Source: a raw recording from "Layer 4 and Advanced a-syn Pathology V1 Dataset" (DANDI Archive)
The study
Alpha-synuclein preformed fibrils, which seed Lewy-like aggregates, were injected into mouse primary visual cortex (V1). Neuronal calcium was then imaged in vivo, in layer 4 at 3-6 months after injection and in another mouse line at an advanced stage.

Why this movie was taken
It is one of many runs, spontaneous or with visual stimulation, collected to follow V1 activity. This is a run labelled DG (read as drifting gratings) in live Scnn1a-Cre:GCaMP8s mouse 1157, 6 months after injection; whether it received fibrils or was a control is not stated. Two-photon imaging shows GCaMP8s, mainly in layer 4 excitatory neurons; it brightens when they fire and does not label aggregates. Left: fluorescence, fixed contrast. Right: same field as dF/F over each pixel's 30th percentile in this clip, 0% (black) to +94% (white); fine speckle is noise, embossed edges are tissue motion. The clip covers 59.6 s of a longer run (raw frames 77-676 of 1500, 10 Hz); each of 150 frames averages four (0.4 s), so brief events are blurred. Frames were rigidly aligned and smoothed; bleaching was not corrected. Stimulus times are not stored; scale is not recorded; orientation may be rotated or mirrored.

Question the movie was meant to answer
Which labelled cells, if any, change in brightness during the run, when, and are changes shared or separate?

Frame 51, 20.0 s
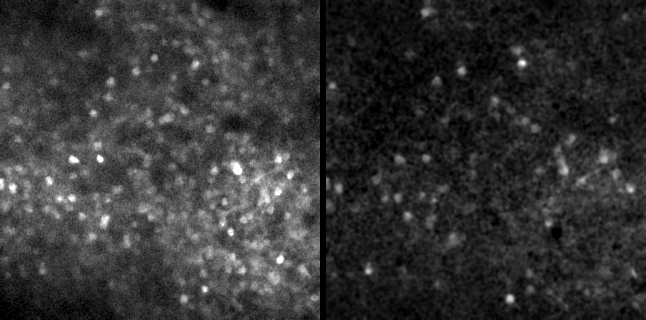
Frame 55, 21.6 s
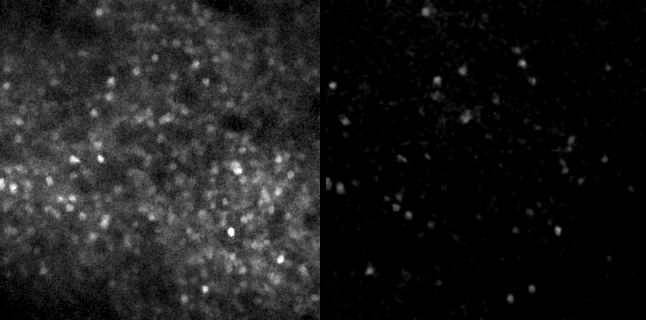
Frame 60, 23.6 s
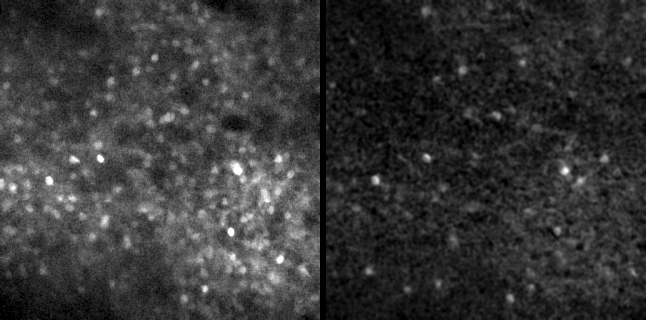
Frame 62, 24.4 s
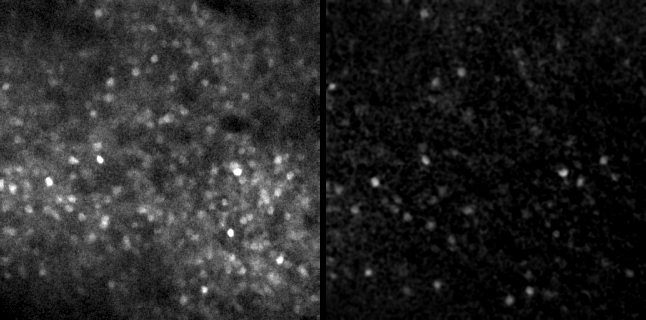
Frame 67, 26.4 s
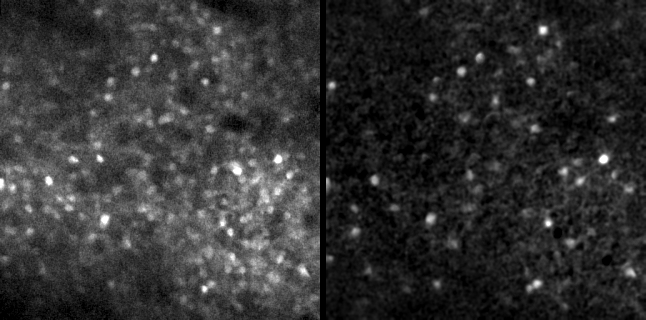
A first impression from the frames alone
One layer 4 soma switches from a low state to a lasting high state after exchanging activity with a neighbour. Seen: the soma is below its own baseline in many early frames (0-3.2, 12.8, 20.0-20.4, 26.4-28.8 s). It rises above baseline at 21.6-22.0 and 29.6-30.4 s, as the upper-left neighbour fades. From about 32 s it is the most active cell to the end (about 28 s), with partial dips at 42.4 and 50.8 s. Its position in the raw image does not change, so sideways displacement of one cell cannot explain the mirror-image pair. Known: layer 4 excitatory cells usually give brief, stimulus-locked responses. Inference: a two-state cell (persistent firing, released inhibition, or failing calcium clearance) is possible, and so is a lasting axial offset or a filled, unhealthy cell. The opposite sign in the neighbour before the switch is the least explained part.

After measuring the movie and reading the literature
A V1 cell lights up and stays on
One visual-cortex neuron, after two bouts of activity of about four seconds each, lit up at 29.6 s and stayed bright for the last 30 s; a close neighbour dimmed as it lit up on two of three occasions, which is rare but is one hand-picked pair with no shown link.

The first reader singled out one bright layer 4 cell in mouse visual cortex, saying that it traded activity with a neighbour and then switched to a lasting high state. The lasting state is confirmed, for one cell in a 60 s excerpt. The trade is seen only in part, and no link between the cells is shown.

What cannot be tested comes first: stimulus and running are not stored, the mouse's injection is unknown, there is no structural marker, the core of the cell clips in the display, frames average 0.4 s, and the excerpt ends before the high state does.

Measured at its unsaturated edge, the cell has two bouts of about four seconds, then jumps at 29.6 s, rises again near 31 s and stays far above its low level for 30 s. Two dips bring it only part of the way down. They follow whole-field brightness, so they are weak evidence for pauses in firing. Dark 'below baseline' episodes reflect the choice of baseline.

The cell does not move and the image does not soften. A focus shift is unlikely, but my cell-pattern test proved insensitive and cannot exclude it. Failing calcium clearance is disfavoured: four seconds earlier the same cell fell from high to near-low in about 1.2 s. Prolonged activity is the best reading; that it is spiking is inference.

The neighbour dims as the bright cell lights up on two of three occasions. This is rare: none of 141 time-shifted versions and one of 194 active cells match it, and 15 of 560 near pairs reach its strongest opposition. I first called it chance using a mismatched comparison, and withdraw that. Against a local switch, the first onset shows no fall, both cells rise together at 14-15 and 23.6 s, their correlation before the switch is zero, two far cells are more opposed in the same stretch, and distant cells match the onset test as often as near ones. It is also one pair, chosen after being seen. Different stimulus preferences would suffice, but that is untested.

The plateau is not unique. Mouse 1001 has cells holding 28 and 21 s; one of five other movies reaches 20 s, and four of five reach 10 s. The cell could not be found in its mouse's other runs.

The record reports no result and no source paper was found. The nearest paper opened, PMC8643497, reports raised activity with normal decay in fibril-seeded somatosensory cortex. What is left is one example, with nothing linking it to synuclein. The full 10 Hz run with stimulus and running records would decide.

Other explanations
Failing calcium handling or an unhealthy, filled cell, about 12%. For: 7th of 329 ROIs in low-state contrast, solid profile, no return to base. Against: normal fall 4 s before; partial dips. A solid profile is not diagnostic at this pixel size.

Axial shift, about 8%. For: no z-stack; the ROI-pattern test is insensitive; more ROIs fall (11.9%) than rise (2.1%) at frame 74, towards the upper end of the range at other times (1.5-19.8% falling; 2 of 16 clearly higher or equal); and the neighbour falls as the soma rises. Against: no sharpness change where 0.5 px blur would show, no break in the image template, and no centroid shift.

Direct competition or released inhibition between the two cells, about 5%, and compatible with prolonged activity. For: falls at 2 of 3 onsets, rare against shift and pair nulls. Against: first onset and two shared rises, zero correlation overall before the switch, equally opposed distant cells, post hoc choice. Opposite edges do not show interaction.

Clipping, baseline choice, 4-frame averaging or excerpting as sole cause, under 2%. Clipping flattens the plateau's top and the baseline makes the dark holes; averaging hides spike-like transients; excerpting hides the end. None makes the step, which is in unsaturated pixels.

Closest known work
Nearest opened: PMC8643497 (passages). Striatal fibrils, GCaMP6s in layer 2/3 of somatosensory cortex at nine months. Same: fibril model, cortical two-photon calcium imaging, raised activity. Differs: event rates and synchrony; transient decay unchanged; no single-cell plateau of tens of seconds in the passages read. Left as new: only a single-cell example, of unknown injection status.

PMC9699699 (passages): long GCaMP expression gives nucleus-filled, abnormal neurons and occasional 'ultralong lasting' calcium signals in culture, possibly tied to cell death. Same: very long signals. Differs: culture, GCaMP6m; nothing shows this cell dying.

PMC11630621 (passages): muscarinic plateau potentials and persistent firing for seconds in rat prefrontal layer 2/3 slices. A candidate mechanism; different area, layer and preparation.

PMC8651654 (passages): highly active neurons persist over weeks in APPPS1 mice. Differs: event-rate classes, another disease model.

PMC5911487 (passages): stimulating one pyramidal cell in mouse V1 significantly activates under 0.75% of layer 2/3 cells. It makes strong pairwise coupling unlikely, but did not image layer 4 followers.

PMC6971207 (passages): layer 4 Scnn1a-Cre somatic responses to a familiar stimulus adapt within session. Differs: endoscope, phase reversals.

PMC5030095 (not opened, abstract only): locomotion and activity in layers 2/3 and 4 of V1; a possible source of sustained drive.

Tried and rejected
Rejected: my own first dismissal of the neighbour as chance. It compared the share of near pairs with any window <= -0.70 (21% here) with a fixed window, although the pair's own lowest window is -0.85; matched counts are 4 of 144 here and 15 of 560 overall. Whole-clip rho -0.45 (shift p 0.03): largely the soma's step, since 14% of 328 ROIs are at or below -0.47. Whole-soma mean: clips. Free-width Gaussian fit: reaches its 3000 bound. Field-wide event at frame 74: not found. ROI-pattern stability as proof against axial shift: too insensitive. Registration of the same cell to other runs: failed. Stimulus period from population onsets: weak here (0.17), clearer only in mouse 1965 (0.44 at 8 s), so stimulus-locking cannot be tested. Neighbours of the mouse 1001 plateau cell: mixed signs.

